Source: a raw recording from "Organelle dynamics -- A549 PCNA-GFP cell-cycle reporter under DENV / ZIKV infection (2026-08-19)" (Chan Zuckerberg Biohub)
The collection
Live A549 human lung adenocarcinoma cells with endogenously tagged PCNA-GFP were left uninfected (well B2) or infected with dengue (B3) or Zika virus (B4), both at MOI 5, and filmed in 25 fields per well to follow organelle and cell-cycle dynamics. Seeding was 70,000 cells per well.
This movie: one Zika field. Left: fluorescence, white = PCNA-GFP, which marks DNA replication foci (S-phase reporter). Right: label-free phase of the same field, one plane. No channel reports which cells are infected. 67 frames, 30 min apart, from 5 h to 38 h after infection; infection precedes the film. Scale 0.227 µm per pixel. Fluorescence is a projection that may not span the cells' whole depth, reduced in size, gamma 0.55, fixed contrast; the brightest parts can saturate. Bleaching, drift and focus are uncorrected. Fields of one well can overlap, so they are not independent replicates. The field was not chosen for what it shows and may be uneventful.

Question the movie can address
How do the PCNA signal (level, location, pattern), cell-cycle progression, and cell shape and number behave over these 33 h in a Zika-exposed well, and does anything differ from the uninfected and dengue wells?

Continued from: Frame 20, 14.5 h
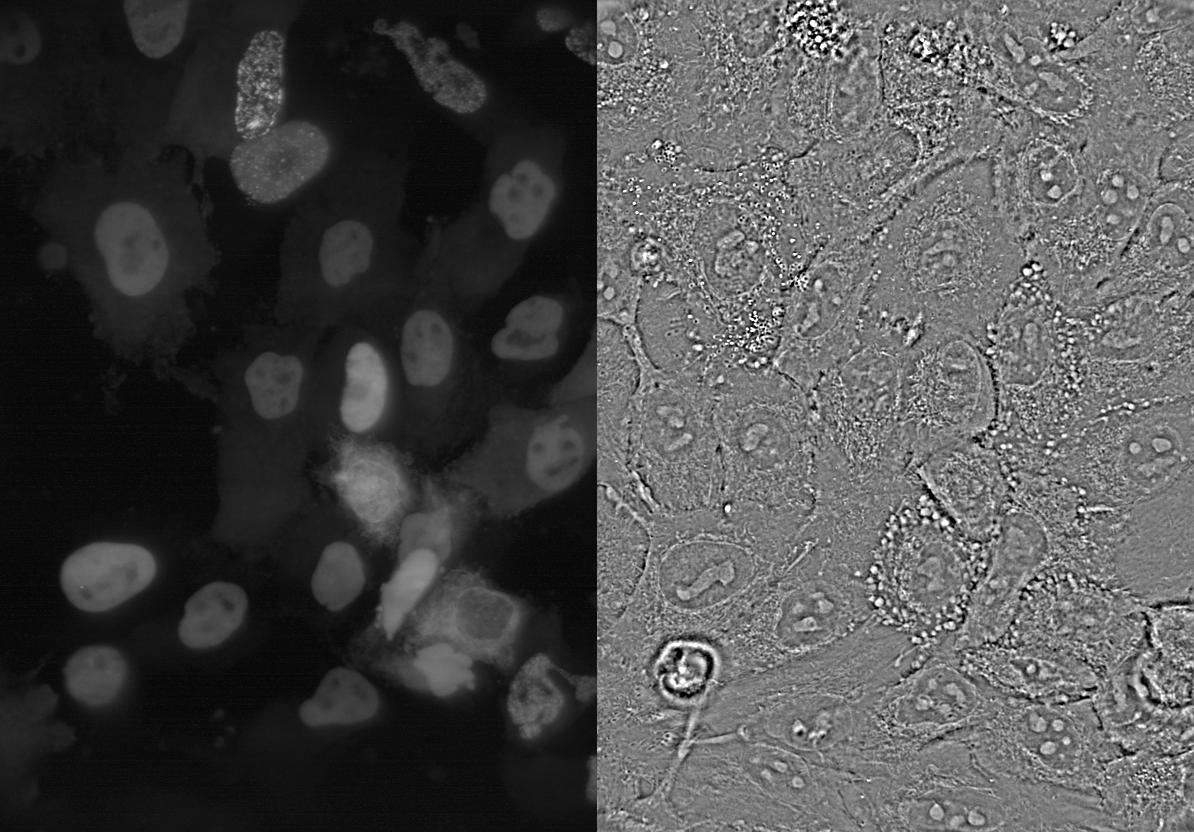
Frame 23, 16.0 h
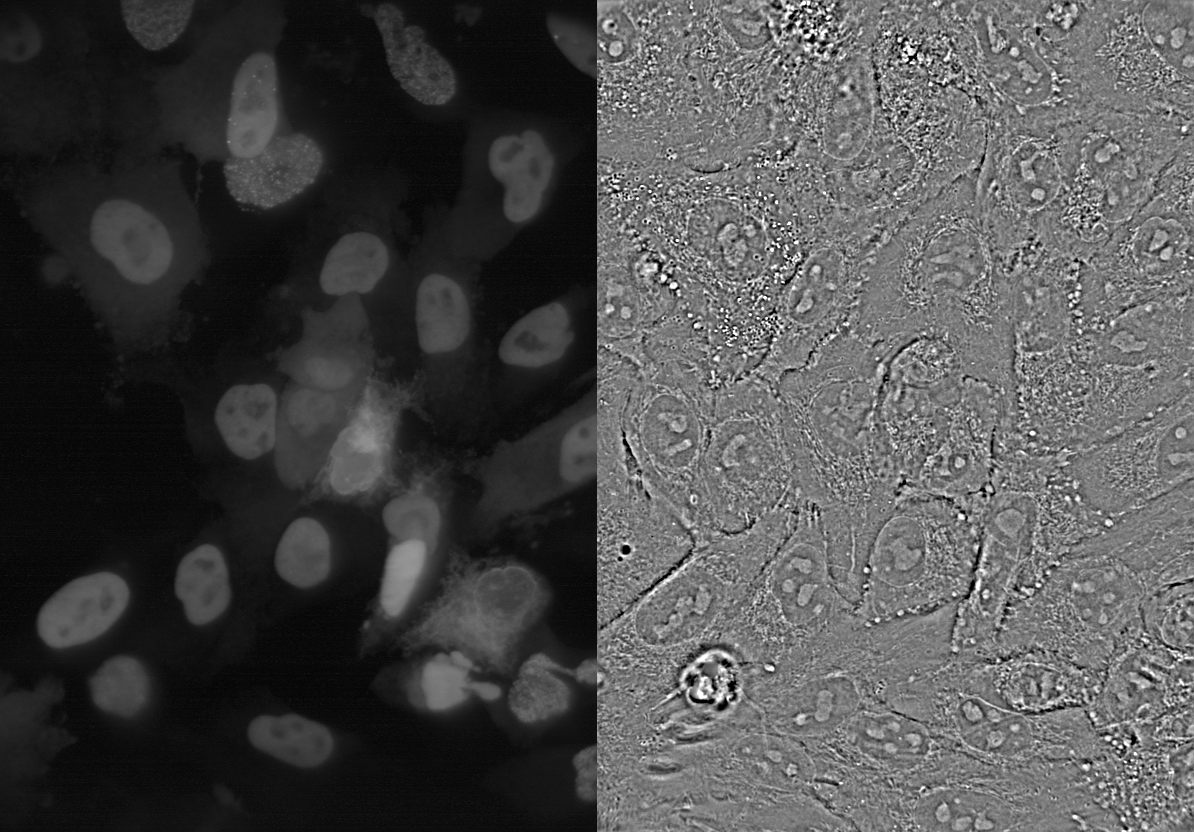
One of the two brightest nuclei passes from G2 through division. It is still smooth at 14.5 h; by 15.0 h its cell is round with dim, even PCNA and a darker midline, fitting metaphase after envelope breakdown. At 15.5 h two blebbing daughters are present, and by 16.0 h they have flattened and PCNA is concentrating in faint new nuclei. Its counterpart loses its last focus but has not rounded, so their cycles are only roughly matched.

The elongated upper nucleus finishes S phase: its foci merge into large late-replication clusters at 15.5 h, then give way by 16.0 h to a smooth pool with a few dots. Its neighbour keeps fine foci, consistent with continuing S phase.

The perinuclear-signal cells show a reticular network and a bright nuclear rim, suggesting ER or filament association. Present since 5 h, this is not evidence of viral remodelling. The compact sphere remains undivided after about 5 h, supporting arrest or death. A lobed bright nucleus nearby extends a bud, cause unknown.

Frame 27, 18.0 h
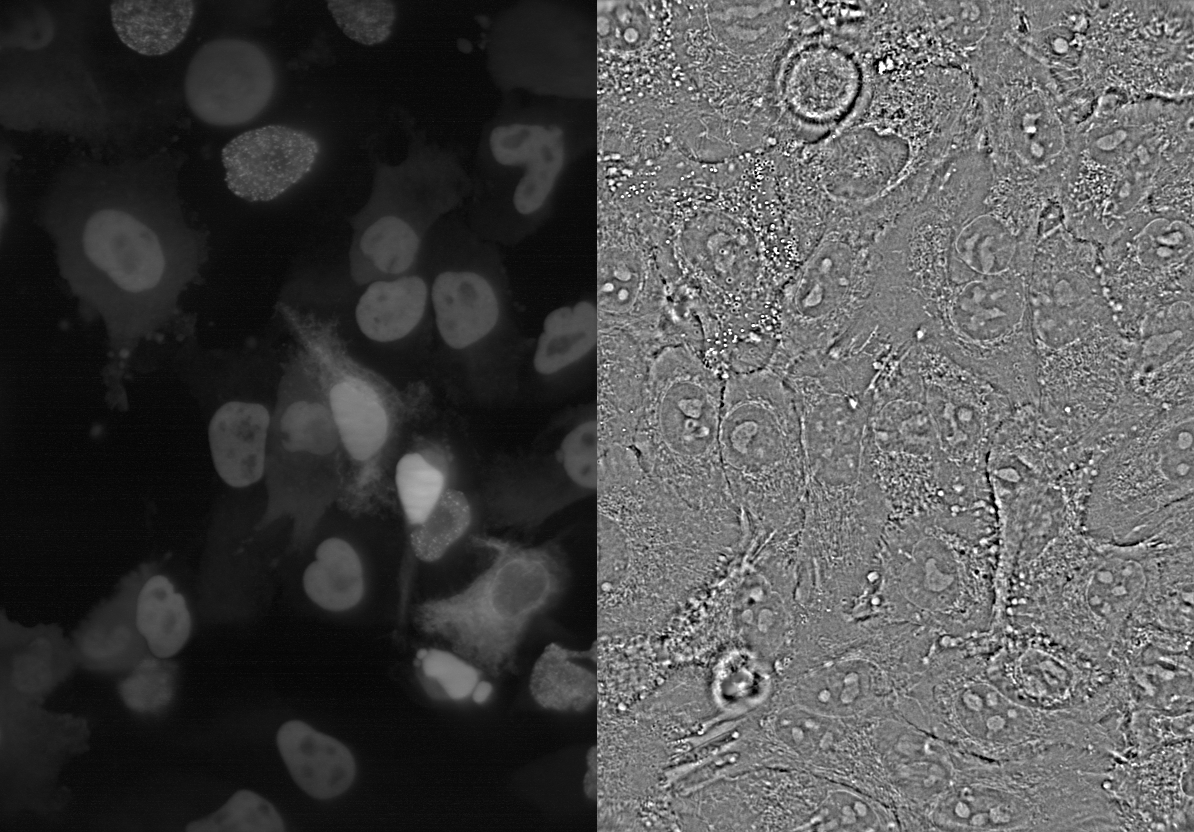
Two more cells that completed S phase go on to divide or enter mitosis. The remaining bright counterpart, focus-free by about 15 h, contracts at 17.0 h and is two round daughters by 17.5 h; they respread with dim, diffuse PCNA by 18.0 h, so its G2 lasted somewhat longer than its partner's. The elongated upper nucleus, almost clear of foci at 16.0 h, is a rounded cell with evenly spread PCNA from 17.5 h, fitting mitosis, but has not yet split. It took about 10.5 h to copy its genome. Its neighbour, which began loading clamps at 8.0 h, is being left behind: ten hours on, its foci are still numerous and fine, a little sharper than at 16.0 h but no coarser, so there is no sign that it has passed early S.

The earlier daughters move apart with re-formed, PCNA-filled nuclei. Beside the very bright nucleus, which narrows to a rod and then recoils, a smooth nucleus gains fine foci at 18.0 h, probably S-phase entry.

One perinuclear-signal cell shifts its PCNA into the nucleus while the other does not, so a permanently faulty fusion is less likely in the first; changed import or binding is possible. The compact sphere remains undivided after 7 h.

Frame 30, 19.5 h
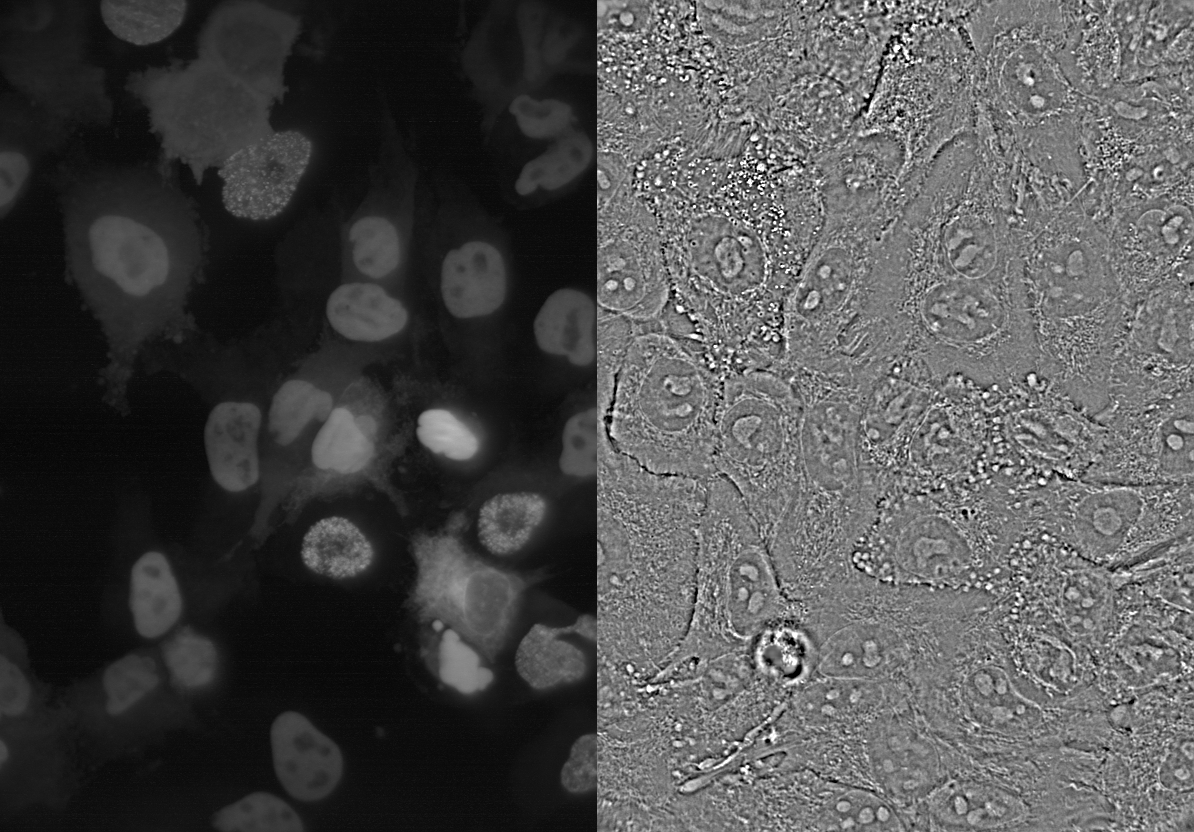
Two cells commit to copying their DNA, and the switch is abrupt. At 18.0 h the nucleus below the bright cluster is smooth and its neighbour only finely speckled; by 18.5 h PCNA fills both with bright foci over darkened nucleoplasm, because free clamps are loaded at many replication sites within about half an hour. By 19.5 h both carry dense, finer-looking foci, supporting early S phase. Their similar timing could mean they are sisters.

The rounded upper cell completes division by 18.5 h, so it was in mitosis rather than dying. Its daughters flatten, but PCNA remains largely diffuse at 19.5 h, so nuclear re-import is still incomplete. The neighbouring nucleus keeps its foci and is still in S phase.

The compact sphere remains small, refractile and undivided after about 8.5 h, making death likelier than prolonged mitosis. One perinuclear-signal cell keeps its network, while the other stays mainly nuclear. S-phase entry and division therefore continue, without showing whether these cells are infected.

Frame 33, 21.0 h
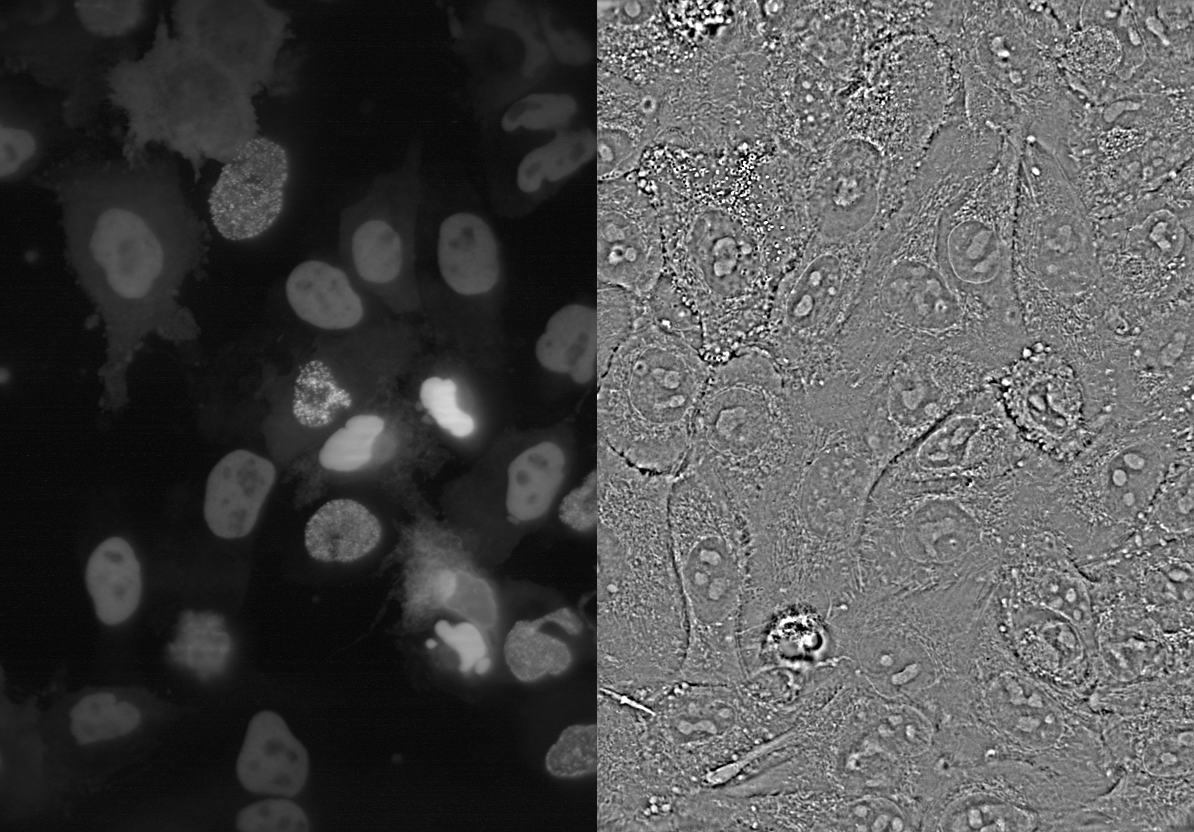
One nucleus loads its PCNA onto chromatin within an hour, most likely entering S phase. The nucleus beside the bright cluster is smooth at 19.5 h, faintly spotted at 20.0 h and packed with bright foci by 20.5 h. By 21.0 h it is smaller and notched, its foci brighter and clumped. Large, patchy foci are also the first sign of S phase in uninfected A549 cells, and in the pair here that entered by 18.5 h, so the clumping alone does not point to damage; that pair took on a finer, denser pattern afterwards. The shrinkage and notch are less usual, so chromatin collapse is not excluded, although crowding by the neighbouring bright nuclei could deform it. The 18.5 h pair still carry dense foci, so ordinary replication continues.

At the upper edge, a cell with a textured nucleus abruptly contracts and blebs at 20.0 h, its PCNA scattered in clumps; this is probably apoptosis, though cytokinesis isn't excluded. The very bright nucleus's cell retracts by 21.0 h while PCNA stays nuclear, arguing against mitosis past envelope breakdown. The compact sphere becomes knobbly, still undivided. Cell stress may be increasing, but a viral cause is unproven.

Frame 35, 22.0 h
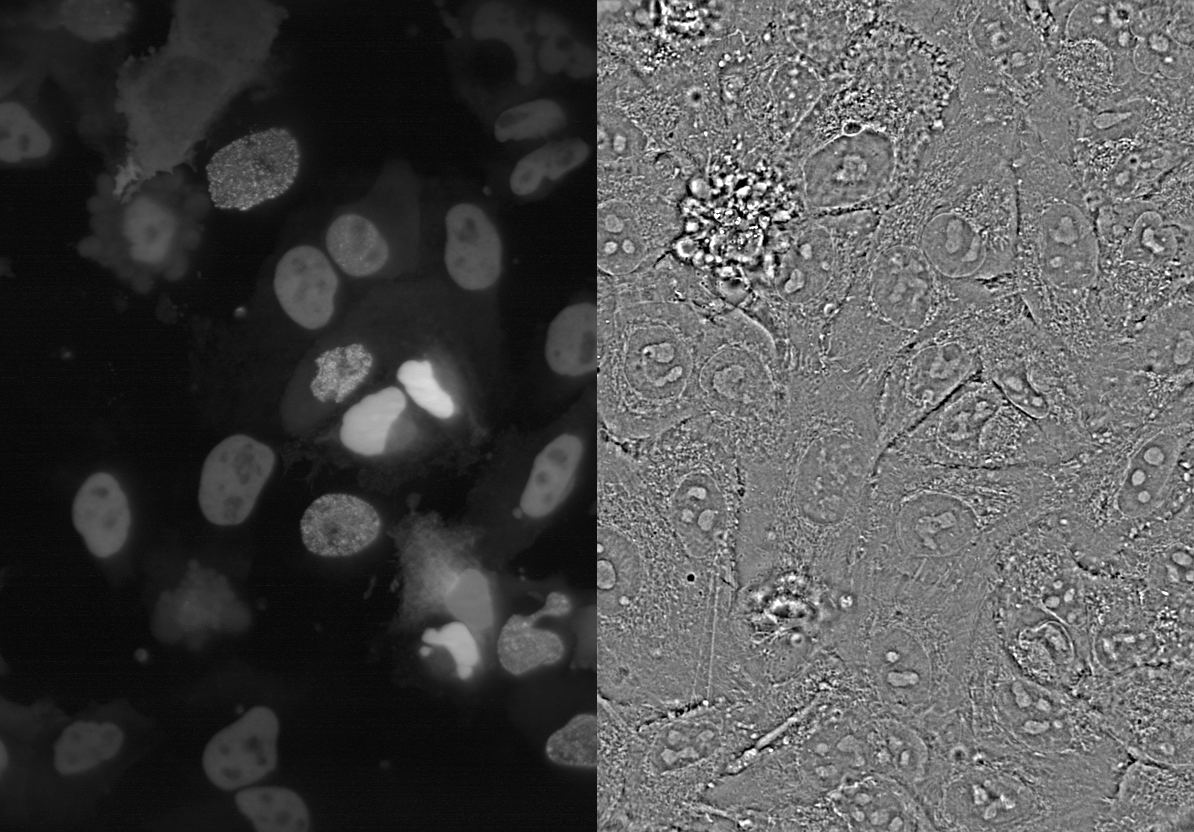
A vesicle-rich cell in the upper field dies, probably by apoptosis. At 21.0 h it is spread, with a smooth nucleus and some cytoplasmic PCNA; by 21.5 h it has contracted, and by 22.0 h it is a cluster of large blebs, fitting actomyosin squeezing a weakened cortex. Its PCNA stays partly concentrated in a small central body instead of spreading evenly, unlike the mitoses seen here. In other work Zika raised caspase-3/7 activity only about two-fold in wild-type A549 cells four days after a low dose (PMC7349056), so virus-driven death is possible, but infection of this cell is unproven.

The upper pair born at 18.5 h fails to restore nuclear PCNA. By 21.5 h nuclei with nucleoli are visible, yet PCNA inside them is only about two thirds as bright as in the cytoplasm. The nuclei have evidently re-formed, so import or nuclear retention is the likelier fault.

The compact sphere, undivided for about 11 h, loses its refractile outline at 22.0 h and becomes broader, with dimmer PCNA; lysis or loss of turgor is likely. The very bright nucleus's cell spreads again. The notched nucleus keeps its foci. A smooth nucleus above gains fine foci at 22.0 h, probably entering S phase.

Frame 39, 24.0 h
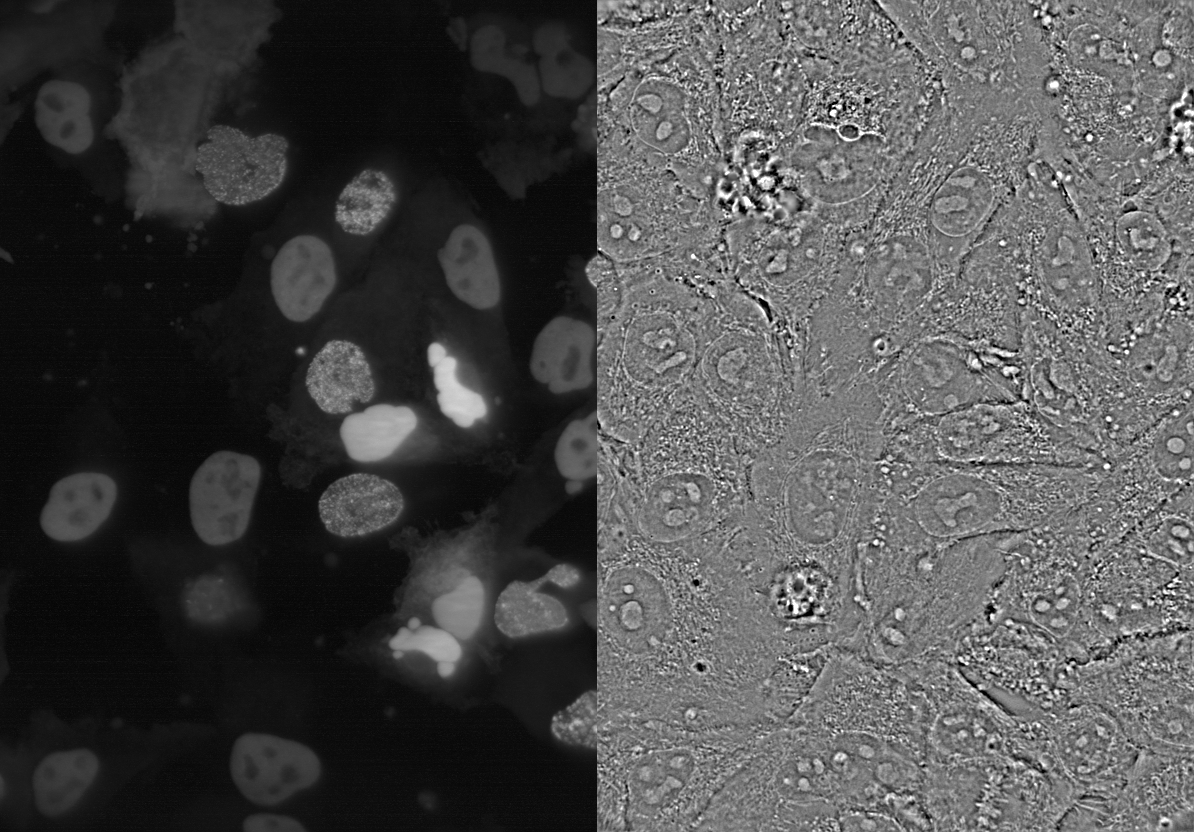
The notched nucleus settles into ordinary replication. Between 22.0 and 24.0 h it expands, rounds up and redistributes its PCNA from clumps into dense, fine foci, as in an early S-phase nucleus; the notch was probably temporary deformation. The smooth nucleus above it follows a similar course, its fine foci becoming bright and numerous by 22.5 h and still present at 24.0 h. The nucleus below the bright cluster is still replicating.

The second perinuclear-signal cell now behaves like the first: PCNA that sat mostly in its cytoplasm shifts inward until its smooth nucleus is about twice as bright as the surrounding network at 24.0 h, with no rounding. Import or nuclear retention has therefore changed without mitosis. The upper daughters born at 18.5 h still show no nuclear concentration.

Death continues alongside. A cell near the upper right edge contracts at 23.0 h, with PCNA breaking into patches, and is a compact cluster of blebs by 23.5 h, probably apoptotic. The vesicle-rich cell's blebs shrink as its PCNA fades. The former sphere becomes a small, knobbly remnant, supporting death.

Two very bright nuclei grow beaded or budded while retaining PCNA, perhaps from compression or a weakened lamina. Viral involvement remains unproven.

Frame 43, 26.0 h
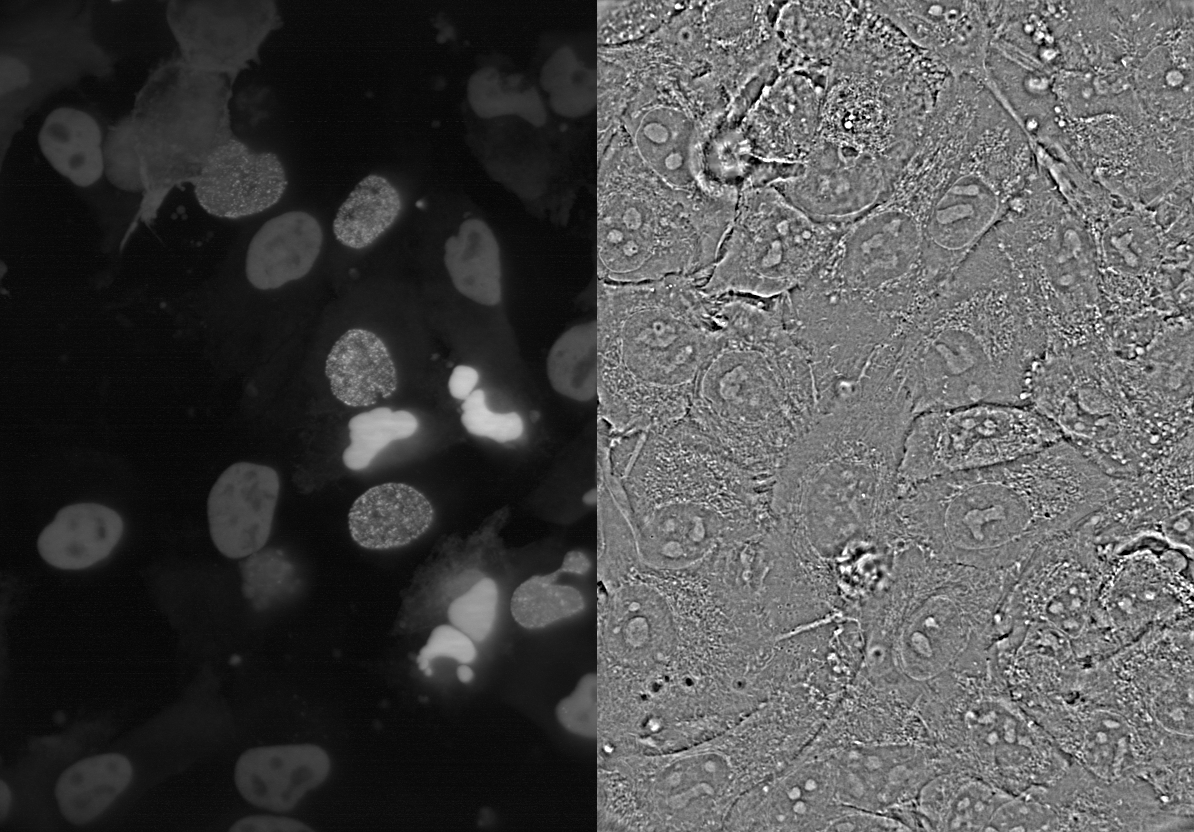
Replication nears its end in some cells while others are still mid-course. The nucleus at the lower right edge keeps large foci through 25.0 h, then is smooth by 25.5 h, so it unloads its clamps and probably enters G2. The nucleus below the bright cluster has carried foci since 18.5 h; they are now coarser over darker nucleoplasm, fitting mid-S after about 7.5 h, with no sign of a stall. The formerly notched nucleus keeps dense foci, supporting replication over collapse.

The beaded very bright nucleus nearly pinches off a rounded lobe by 26.0 h, and its neighbour bends into an L. Both keep PCNA inside, so the envelope has not broadly ruptured; cytoskeletal squeezing of a weak lamina is a guess.

At upper left, one of the two daughters born at 18.5 h pulls in its margins, leaving retraction fibres beside the flattening dead remnant: reversible contraction or early stress. Seven and a half hours after division, neither sister has concentrated PCNA in its nucleus, whereas earlier daughters in this field did so within about an hour. Lasting failure of import or retention is now likelier than delay. I see no clear division or new death.

